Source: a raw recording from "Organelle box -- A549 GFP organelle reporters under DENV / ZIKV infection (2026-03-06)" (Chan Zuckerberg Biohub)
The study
Live A549 human lung adenocarcinoma cells, each well carrying one GFP-tagged organelle marker, were imaged in 3D every 6 h on a spinning-disk confocal, in two uninfected wells, a Dengue-virus well and a Zika-virus well.

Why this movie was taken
It is one field of the uninfected control, well B1, one of 18 control fields with this marker (wells A1 and B1), filmed for comparison with the infected wells. Nobody chose it for what it shows. Left: GFP-tagged MAP4, a marker for microtubules, as the archive's maximum projection, which may not span the cells' whole depth; it is shown reduced in size, at gamma 0.7 and fixed contrast, and the brightest parts can saturate. Right: label-free phase of the same field, one plane, reconstructed from brightfield. There are only 4 frames, at 0, 6, 12 and 18 h after the first; filming began a few hours after virus was added to the infected wells. Scale 0.353 µm per pixel. Cells can move, divide or detach unseen between frames. Bleaching, drift and focus are not corrected. Fields of one well may overlap and are not independent replicates.

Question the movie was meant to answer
Without virus, what do the cells and their MAP4 signal look like over 18 h, and what, if anything, changes?

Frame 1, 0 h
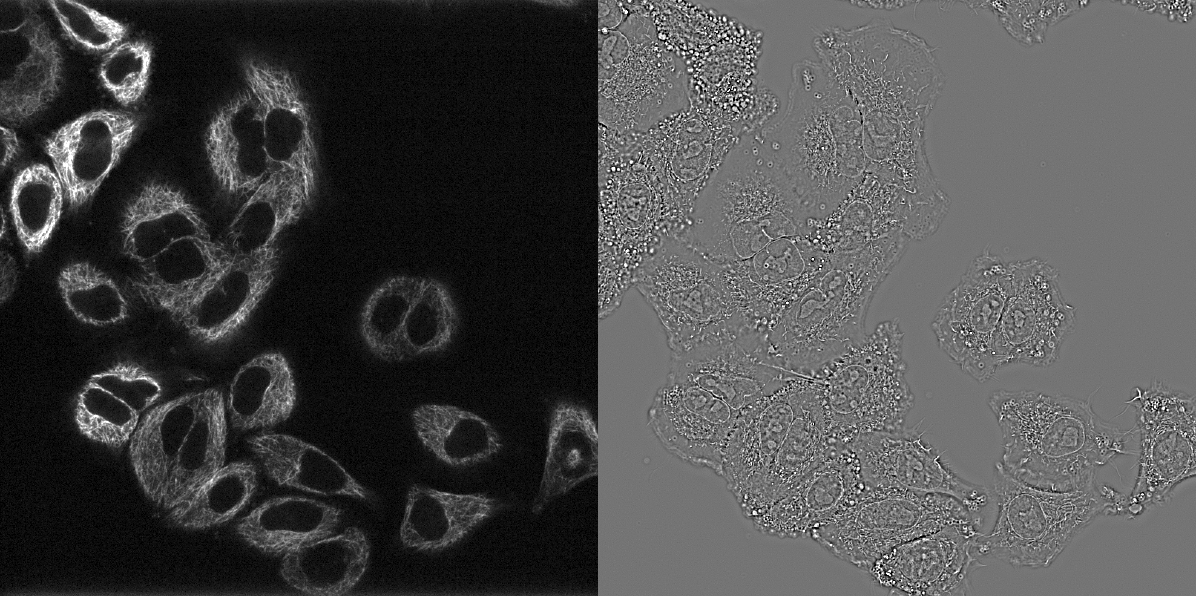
These are A549 lung epithelial cells, whose microtubules act as tracks for organelle transport, help maintain cell shape and, at division, are rebuilt into a spindle. MAP4 binds along the microtubule lattice and stabilises it, so MAP4-GFP reports where polymer carrying this protein lies. Zika virus is known from other work to gather microtubules into cages around its replication sites in some cell types, though not in all (PMC10766649); this uninfected field shows what growth, migration and division do alone over 18 h.

At this first time point the cells are adherent and in interphase: MAP4 forms dense, curving filaments around dark nuclei that largely exclude it, and no mitotic spindle is visible. Several nuclei already look notched or bilobed, so such shapes are part of the starting state. Others are closely paired with only a thin MAP4-bearing strip between them, as in the isolated pair away from the colony; these may be recent sisters, tightly packed neighbours or binucleate cells. MAP4 signal varies between cells, strongest in a group at the border of the field, next to dimmer cells that phase shows touching them; this probably reflects unequal expression, though cell height could contribute. Phase shows cytoplasm and thin lamellae extending well beyond the filaments, which cover only about 70% of the cell area, so the projection probably misses part of the peripheral network. The cells form a loose, subconfluent colony with free substrate alongside, leaving room to spread and divide.

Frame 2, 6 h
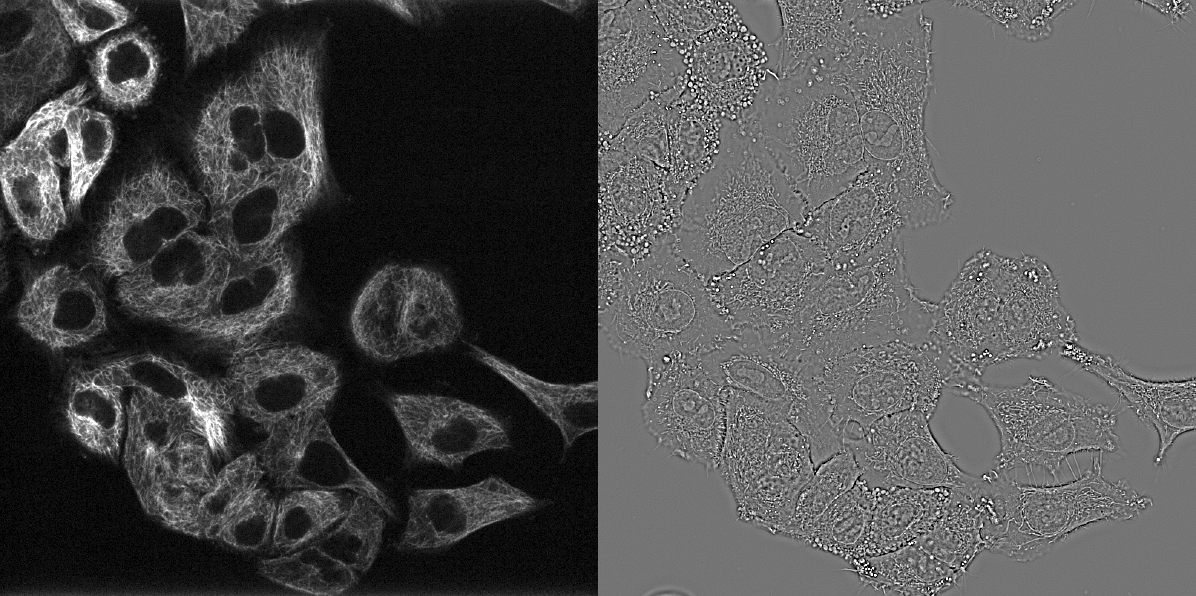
Over these 6 h the uninfected cells move, change shape and probably divide. At the bottom of the colony one cell with a long nucleus has been replaced by two neighbours meeting along a straight border, with nuclei of about 80 µm² each against roughly 175 µm² before, as expected of daughters. The large-nucleated cell below it has likewise given way to two. Both divisions would have finished unseen, and each new cell already has an interphase array; no spindle is visible.

Phase also shows real movement: the cell-covered area grows from about 56 to 64% of the field, the colony margin now meets the formerly isolated pair, and a cell from the opposite side has reached a long process to that pair's border, its microtubules running along the process. Such alignment probably supports elongation and directed transport. Two neighbours below have instead pulled apart, still joined by thin strands, and the upper free edge has drawn in, with filaments now running parallel to it.

In the central colony MAP4 covers wider areas, but phase already showed cytoplasm there at 0 h, and filaments now overlie some nuclei, so a different sampled depth probably explains much of this. The strongly labelled pair near the lower colony has moved its nuclei apart, from about 17 to 25 µm between centres; no border is resolved between them, so two cells or one binucleate cell both remain possible. Several nuclei are still notched, with MAP4 filaments entering the clefts; microtubules may indent them, but lobing could precede the filaments.

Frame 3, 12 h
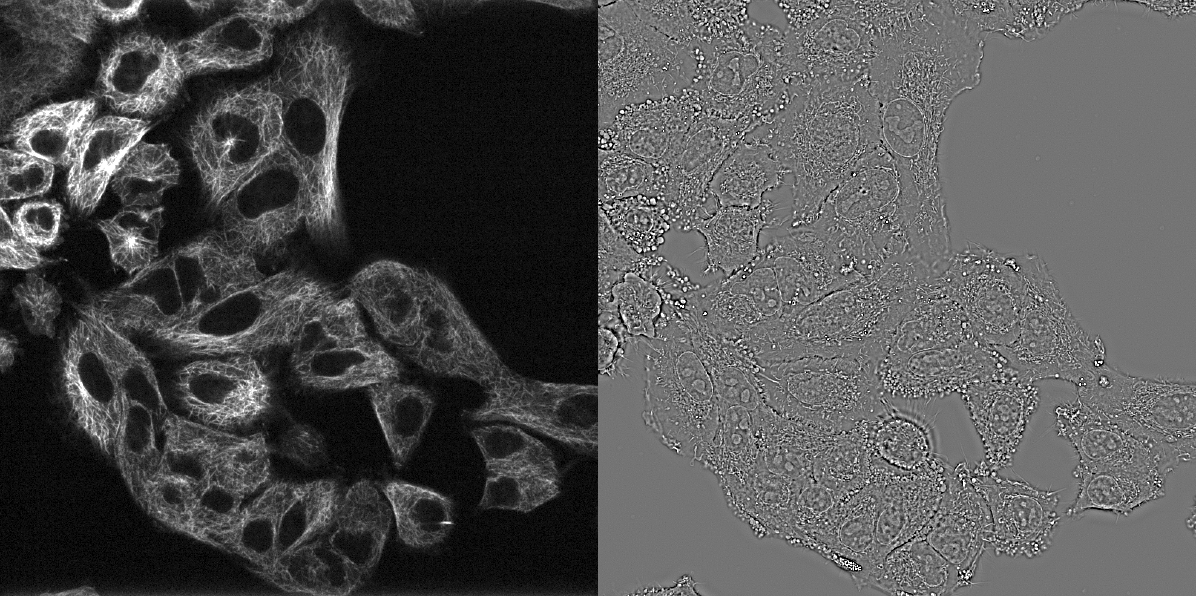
The uninfected colony has probably added several cells by division while its margin joins up; visible nuclei number about 39 against 30 at 6 h, a few of them newly inside the field. On the side away from the free substrate, two small adjacent cells have appeared where a broad cell lay at 6 h, with bare gaps around them. MAP4-decorated microtubules radiate from a bright focus in one and less sharply in the other, fitting sisters rebuilding interphase arrays from their centrosomes after mitosis. Just beyond them a flat cell has given way to two small, compact, phase-bright cells, one cut by the field border, with a simple fan of filaments in the complete one: probably a second pair re-spreading. No division itself was caught.

Phase also shows one rounded cell within the lower colony, close to where a flat cell with a large nucleus lay at 6 h. Its MAP4 is faint and no spindle is resolved, probably because it rises beyond the sampled depth, so it may be mitotic or detaching.

In an upper cell, the nucleus now appears curved around a bright focus of radiating filaments, probably the centrosome. This strengthens the idea that nuclear clefts are linked to microtubules, without proving they cause them. Cells along the free edge and in the centre have elongated, with bundles aligned along their length, and the once-distant stretched cell has merged its margin with the colony. All this occurs without virus.

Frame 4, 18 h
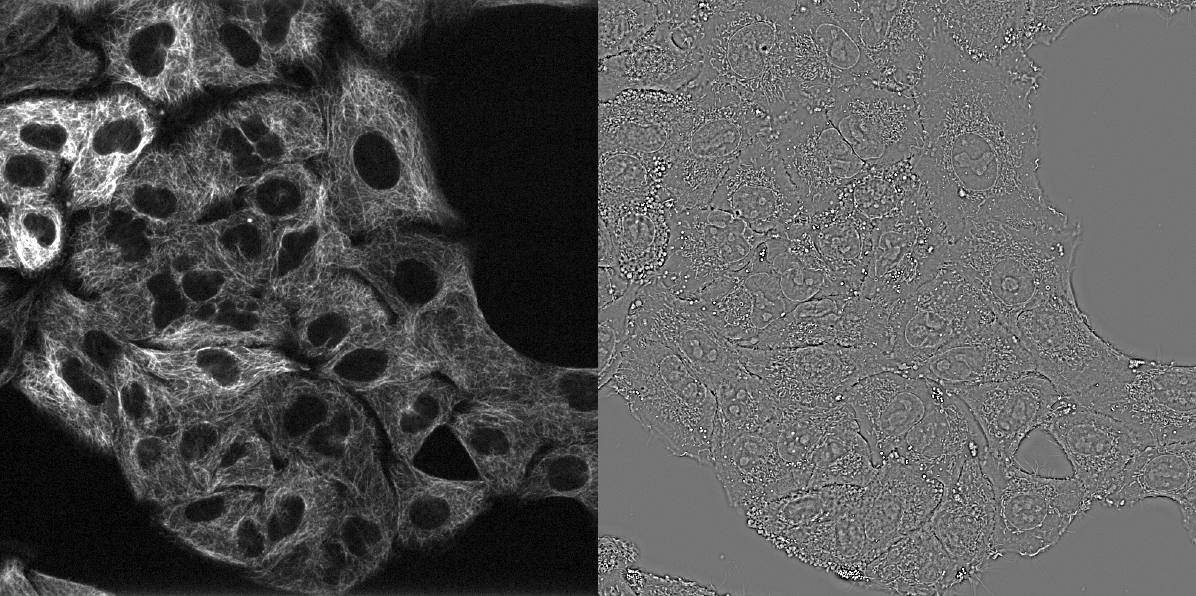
The uninfected colony has closed into a nearly continuous sheet, in this last interval mainly by spreading and migrating: cell cover rises from about 69 to 79% of the field, while visible nuclei go only from about 39 to 41. The cells have filled the gaps between the upper and central groups, leaving a small triangular opening among the lower neighbours. The upper free-edge cell has moved its nucleus outward by about 28 µm and largely replaced its long parallel bundles with a broad mesh around its oval nucleus, as expected when an elongated cell flattens and its dynamic microtubules reorganise.

The rounded cell is gone, and two flat, touching nuclei occupy its place. That favours completed mitosis over detachment, but no border is resolved between them, so a binucleate cell or incoming neighbours cannot be excluded. The small presumed sisters no longer show bright asters; spread cells with interphase networks now fill that area, and the compact phase-bright pair is gone from the field border, both consistent with maturation after division.

More nuclei crowd the centre, several apparently lobed. Some of this is only MAP4 strands crossing or separating nuclei: phase shows a single oval where one looks fragmented, and two touching nuclei where another looks multilobed.

MAP4 still decorates filaments throughout, stays unequal between cells and shows no spindle. Over 18 h without virus, then, arrays are remodelled with cell shape and crowding, without evident network collapse or widespread cell loss.

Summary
MAP4 binds and stabilises microtubules, dynamic polymers that help shape cells, carry organelles and build the mitotic spindle. At 0 h these A549 cells formed a loose colony with dense interphase arrays around largely MAP4-excluding nuclei, some already notched. By 6 h two cells at the bottom had probably divided, one leaving two daughters with nuclei about half the earlier size; the colony margin had met a formerly isolated pair, and one cell had extended a long, microtubule-filled process. At 12 h two small neighbouring cells, one with a clear aster, and a second compact, phase-bright pair suggested more recent divisions; phase showed another cell rounded, with faint MAP4. Cells at the free edge and in the centre had elongated, with parallel bundles along their length. By 18 h a nearly continuous sheet filled most gaps. Two flat, touching nuclei lay where the rounded cell had been, and the upper free-edge cell had broadened, its bundles largely giving way to a mesh. Visible nuclei rose from about 27 to 41 while cell cover rose from about 56 to 79% of the field, so area per nucleus hardly grew: the sheet filled mainly by adding cells, through division and some entry from outside. Microtubule arrays were thus repeatedly remodelled as cells moved and crowded, yet stayed filamentous.

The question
The movie answers partly. All four frames show mostly attached cells with filamentous MAP4 around mostly dark nuclei, unequal signal between cells and no resolved spindle, although another control field shows clear spindles with this marker. What changes is cell number and arrangement: an open colony at 0 h becomes a crowded, nearly closed sheet at 18 h, while arrays shift between perinuclear mesh, aligned bundles and asters (clearest at 12 h). No network collapse or widespread cell loss is evident. MAP4 filaments cover about 69% of the cell area at 0 h and 92% at 18 h; the early rise also occurs in the two infected and three other control fields compared, so it may reflect sampled depth or cell flattening common to the plate, and cannot be read as new polymer. Six-hour gaps hide divisions and prevent reliable tracking. Notched nuclei and radial arrays cannot by themselves be called viral effects; one field cannot establish their frequency.

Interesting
1. Several nuclei look notched or multilobed from 0 h on, and at 12 h one appears to curve around a bright filament focus. Centrosomal microtubules may indent nuclei; in neutrophils, microtubules and dynein drive nuclear lobing (PMC8019731). Lobes formed after faulty mitosis could look similar, and in some cells phase shows that MAP4 strands merely cross an oval nucleus or separate two. Confidence is moderate for the association, low for cause. Test with DNA, lamin and centrosome markers, rapid imaging and brief nocodazole treatment.

2. MAP4 stays brightest in a cluster at the field border, away from the large free area, at every time point, averaging about 1.6 to 1.8 times the signal elsewhere. Related cells may inherit similar reporter expression; cell height or polymer density could contribute. Confidence is high for the clustering, low for inheritance. Track lineages and compare GFP with total tubulin through full-depth stacks. High MAP4 might also alter microtubule stability, testable by nocodazole resistance.

3. At 12 h a small lower cell carries a short, intensely bright bar at its margin, about 4 µm long. It is probably an artefact or a drifting particle: it lies exactly along the image rows, has no counterpart in phase and joins no sister, whereas a likely midbody in another control field is a pair of bright bars between two cells. A midbody remnant is not excluded. Confidence is low. Image every few minutes with a midbody marker such as MKLP1.

